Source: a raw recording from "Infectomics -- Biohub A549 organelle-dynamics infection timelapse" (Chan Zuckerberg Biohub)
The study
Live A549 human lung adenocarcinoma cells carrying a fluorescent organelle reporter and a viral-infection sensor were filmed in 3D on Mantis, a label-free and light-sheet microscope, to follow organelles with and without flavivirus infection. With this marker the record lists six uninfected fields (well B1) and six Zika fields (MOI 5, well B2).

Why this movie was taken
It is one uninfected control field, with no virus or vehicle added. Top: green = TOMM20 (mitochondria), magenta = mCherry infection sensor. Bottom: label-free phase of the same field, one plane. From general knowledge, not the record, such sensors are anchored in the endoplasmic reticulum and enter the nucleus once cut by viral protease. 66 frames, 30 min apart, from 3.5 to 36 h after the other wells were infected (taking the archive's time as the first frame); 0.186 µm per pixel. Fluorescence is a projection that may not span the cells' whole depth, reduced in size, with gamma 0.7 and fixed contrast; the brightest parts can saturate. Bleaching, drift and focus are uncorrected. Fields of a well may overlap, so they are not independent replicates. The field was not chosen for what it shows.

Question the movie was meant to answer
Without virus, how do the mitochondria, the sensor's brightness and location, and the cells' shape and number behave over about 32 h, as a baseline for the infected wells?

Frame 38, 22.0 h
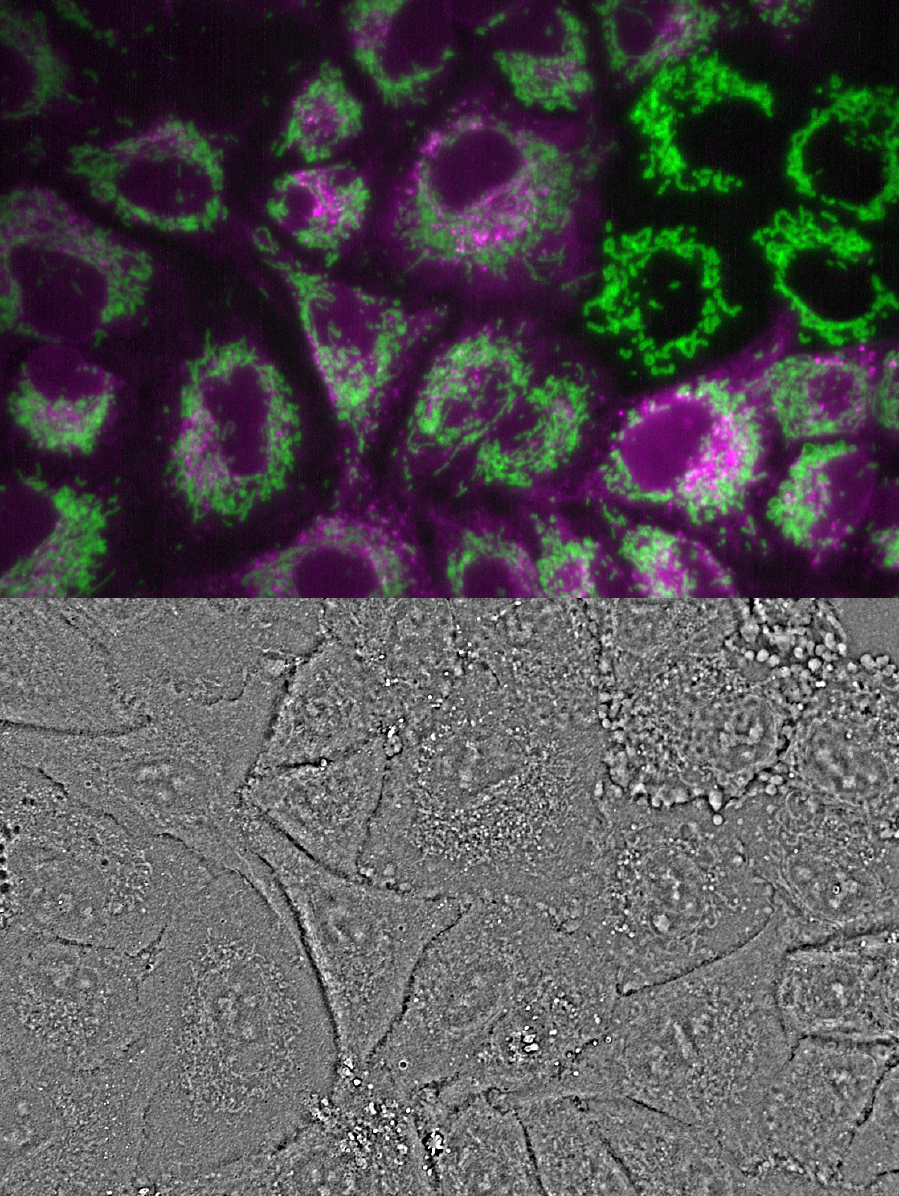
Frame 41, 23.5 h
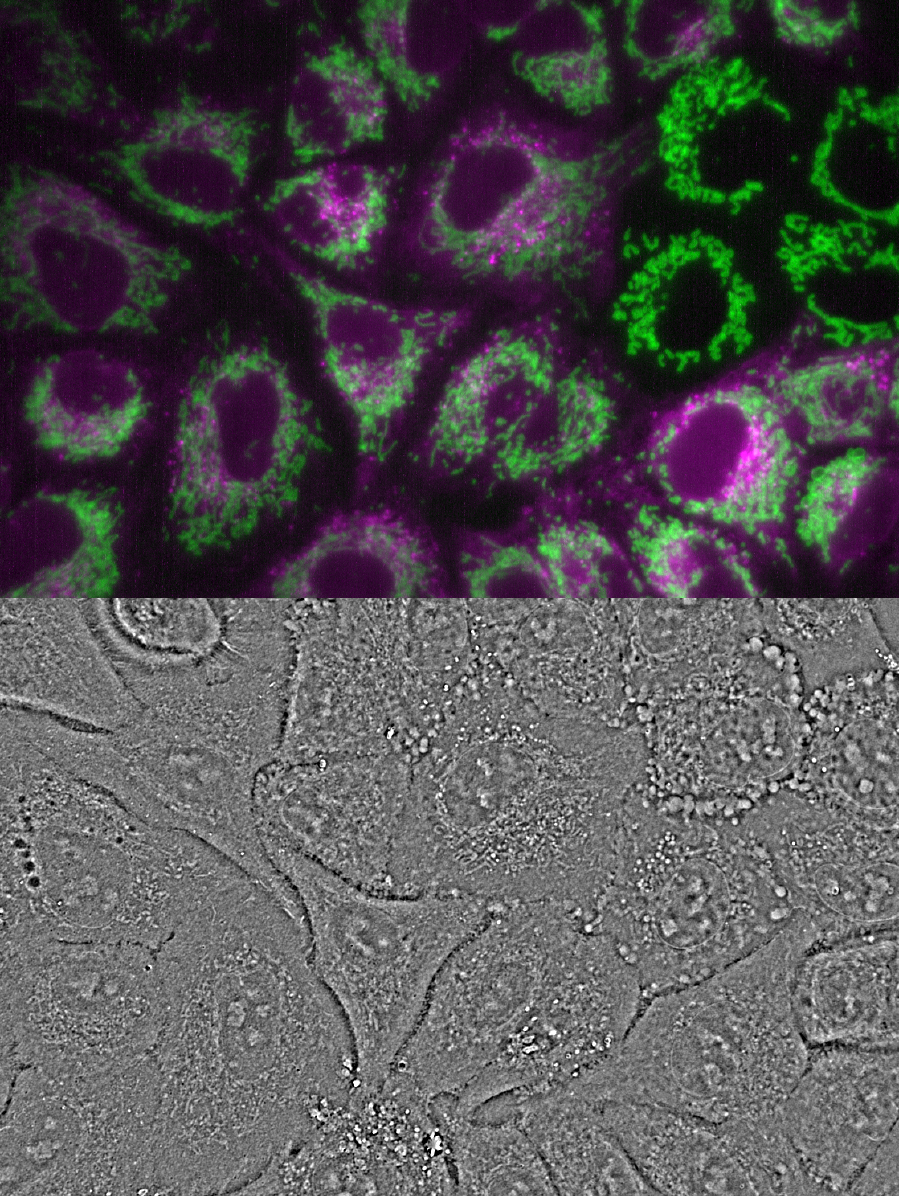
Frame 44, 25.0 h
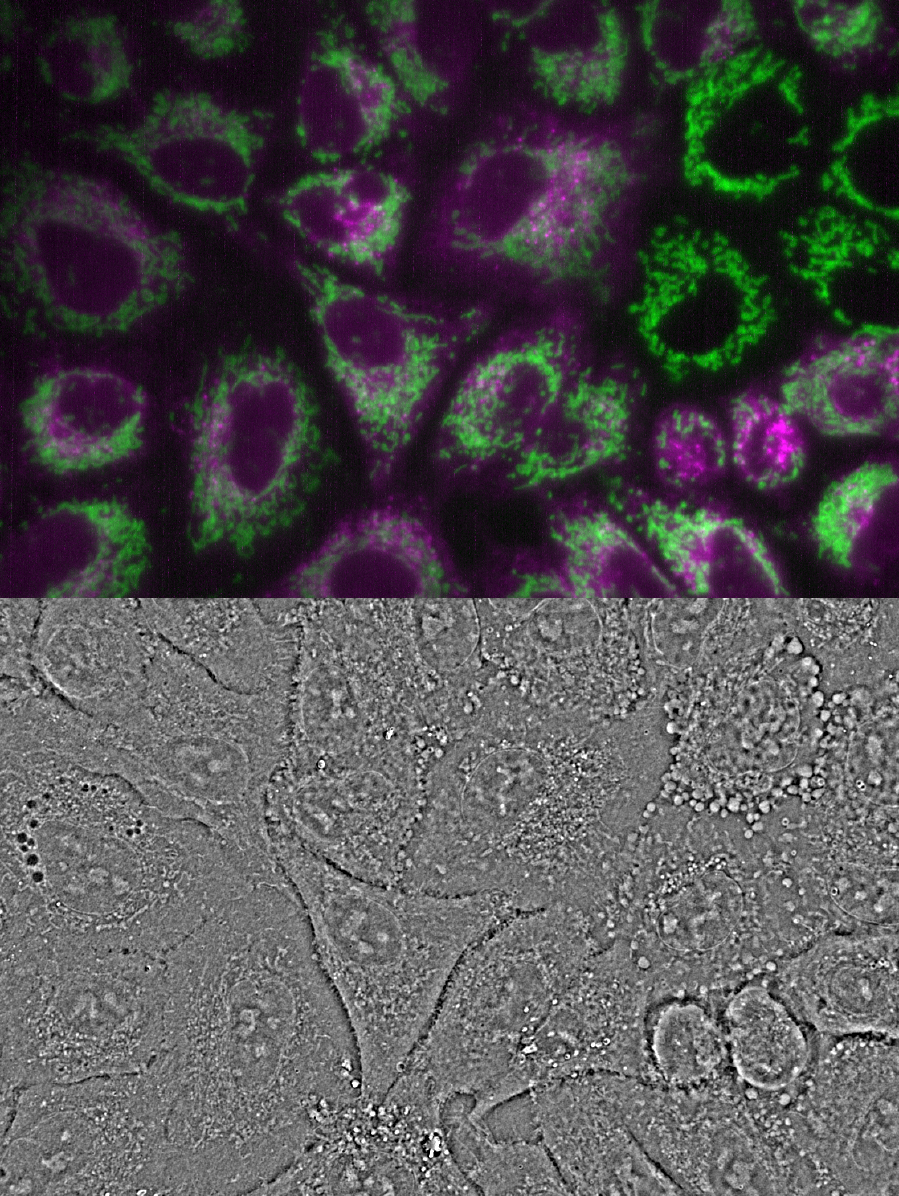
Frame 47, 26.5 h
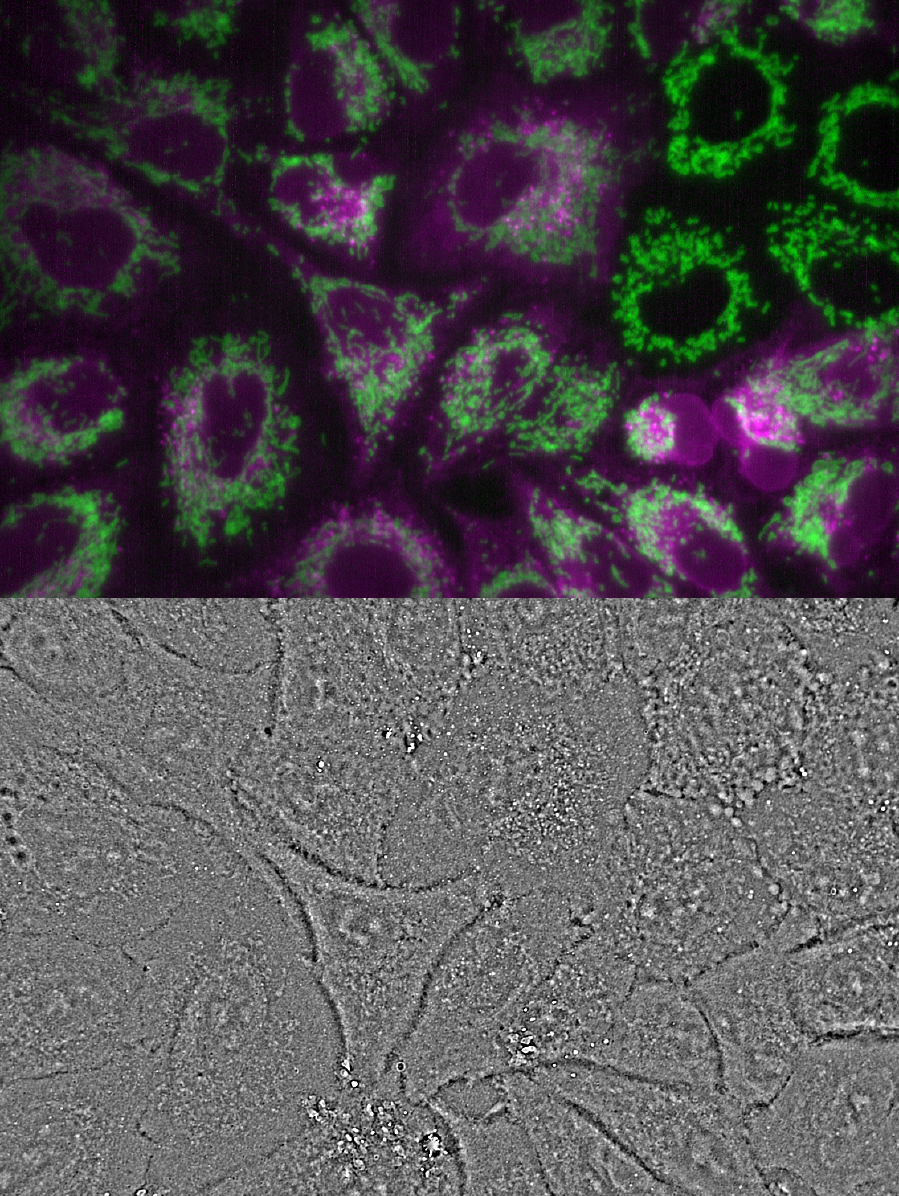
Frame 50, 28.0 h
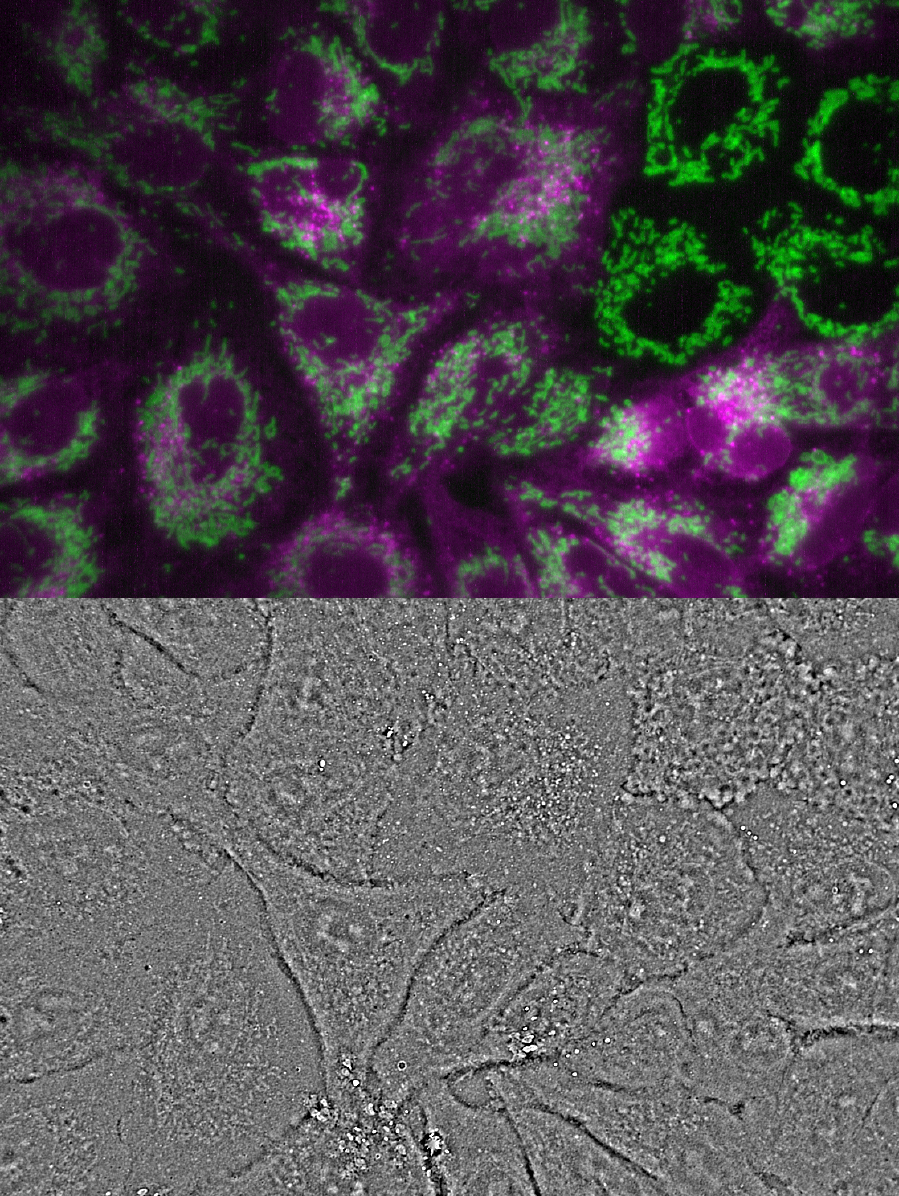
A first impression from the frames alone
Two TOMM20-bright sister pairs switch together from linked, looped mitochondria to short pieces, and stay that way alive. Seen: the looped tubules held from about 8.5 to 20 h open into short rods between about 21 and 25 h. They do not recover by 36 h, and sensor-positive neighbours show no matching shift. The pairs were born about 1.5 h apart (4.5 and 6.0 h), so the change comes long after mitosis and cannot be mitotic fission. Known: losing inner-membrane fusion (OPA1 processing under stress) or raising DRP1 activity gives lasting short mitochondria in living cells. Inference: the shared timing suggests either an inherited state or a dose limit reached by the cells with most fluorophore, such as phototoxicity or an overloaded import receptor.

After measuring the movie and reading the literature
Two bright cells' mitochondria break up, stay short
In one uninfected control film, two of four unusually bright lung cancer cells went over about five hours from long looped mitochondria to short pieces and stayed alive that way; one changed later, one hardly at all, and the cause was not tested.

Two of four bright cells in one uninfected movie changed strongly. No test of why could be run: there is no light-dose control, raw stack, cell-cycle marker or molecular readout, and no second bright colony was found.

The four cells lie at the upper right, nearly lack the sensor, and are almost twice as bright in TOMM20 as their neighbours. They arise from two divisions, complete at 4.5 and 6.0 h. For hours their mitochondria form thick, linked and looped tubules.

In the lower-left and lower-right cells, skeleton ends per micrometre, a measure of how broken up the network is, rise from 0.32 to 0.76 and from 0.37 to 0.85, with best steps at 24.0 and 25.0 h. Separate rods are visible, there is no recovery by 36 h, and all four cells are still present. Dimming and blurring early frames does not reproduce this.

Several parts of the first reading fail. The upper-left cell shows no clear change by this measure (0.54 to 0.57), though its object count rises somewhat late; the upper-right changes late and partly outside the frame. The strong switchers are one sister from each division, against a state inherited by pairs. Neighbours also drift, from 0.69 to 0.78, as do three of four other control fields; the fourth, measured over fewer frames, barely does. The switching cells start unusually connected and end near their neighbours' value, so this is largely a return to the local norm.

No control window rose by 0.35 (0 of 95, largest 0.318). Over nearly matching frames the two cells rose 0.36 and 0.39, a modest excess, against windows that mix cells and started higher.

Projection and acquisition could contribute. Mean red steps at 18.5 h in four movies, frames at 24-26 h are dim, the neighbours' own best step is 24.0 h, and crowded tubules merge in segmentation. Rods that stay resolved for ten hours afterwards argue against this being everything, but raw stacks are needed.

TOMM20 dims about 40-50% in all four bright cells. The upper-left dims without a clear switch, so brightness is not sufficient. Well-wide stress, light, TOMM20 load and cell-cycle timing remain untested. The strong steps fall 19-19.5 h after birth, and HeLa mitochondria fragment in G2, but their sisters do not follow and no division was seen. The useful message for the baseline is that uninfected mitochondria shorten and dim slightly over 32 h here, so infected wells should be compared time for time.

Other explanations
1. Projection, focus or acquisition change as the main cause, about 20%. For: the projection may miss depth; red step at 18.5 h in four movies; dim frames 24-26 h; neighbours step at 24.0 h; beaded borders and granular phase in UL and UR suggest changing height. Against: rods stay resolved for 10 h after focus returns; degradation fails to mimic it. Not excluded without raw stacks.

2. Light damage scaling with fluorophore, about 15%. For: brightest cells, well-wide drift, dimming. Against: UL is as bright with no clear switch; brightness falls before the shape changes in LR (23.0 then 25.0 h) and UR (21.5 then 28.5 h), together in LL. No dose control.

3. Cell-age or cell-cycle timing, about 10%. For: LL and LR step 19.5 and 19.0 h after birth; HeLa mitochondria fragment in G2. Against: sisters UL and UR do not follow; neighbours of other ages step at 24.0 h; no bright cell was seen dividing by 36 h. n = 2.

4. TOMM20 load easing as signal falls, about 10%. For: dimming in the same hours. Against: UL.

5. State inherited by sister pairs, under 5%. Against: the strong switchers are one per pair.

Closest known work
- PMC3542011, nearest (opened, passages): HeLa mitochondria networked at G1/S, fragmented in G2. Same: network to fragments within a cell cycle. Differs: synchronised, fixed cells, before mitosis. Left as new: only that 2 live bright A549 cells stayed fragmented over 10 h with no division seen.
- PMC11853634 (opened, passages): imaging light reshapes mitochondria in dye-stained fibroblasts. Differs: pearl-necklace form, red dyes.
- PMC13116223 (opened, passages): long static A549 culture lowers respiration and raises ROS. Differs: days 4-25; no mitochondrial-shape result in the passages read.
- PMC6277708 (search opening only): blue light and fission in R28 retinal cells.
- PMC4441460 (search opening only): hyperfusion at G1-S, fragmentation before mitosis.

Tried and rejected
Length-weighted component size: same direction for LL and LR but noisy because clumps merge. First mask for summed signal failed at frames 42-46 from red halo; relative mask used later. LR and UR summed signal not relied on, since cells move or leave the mask. Rejected as sole cause: saturation, plain dimming, blur. Rejected: death by 36 h; mitotic fission. A folder already present (other9) was measured in a check but its identity was not confirmed, so it is not counted. No direct match in searches for TOMM20 overexpression with clumping or for sister-cell switches.

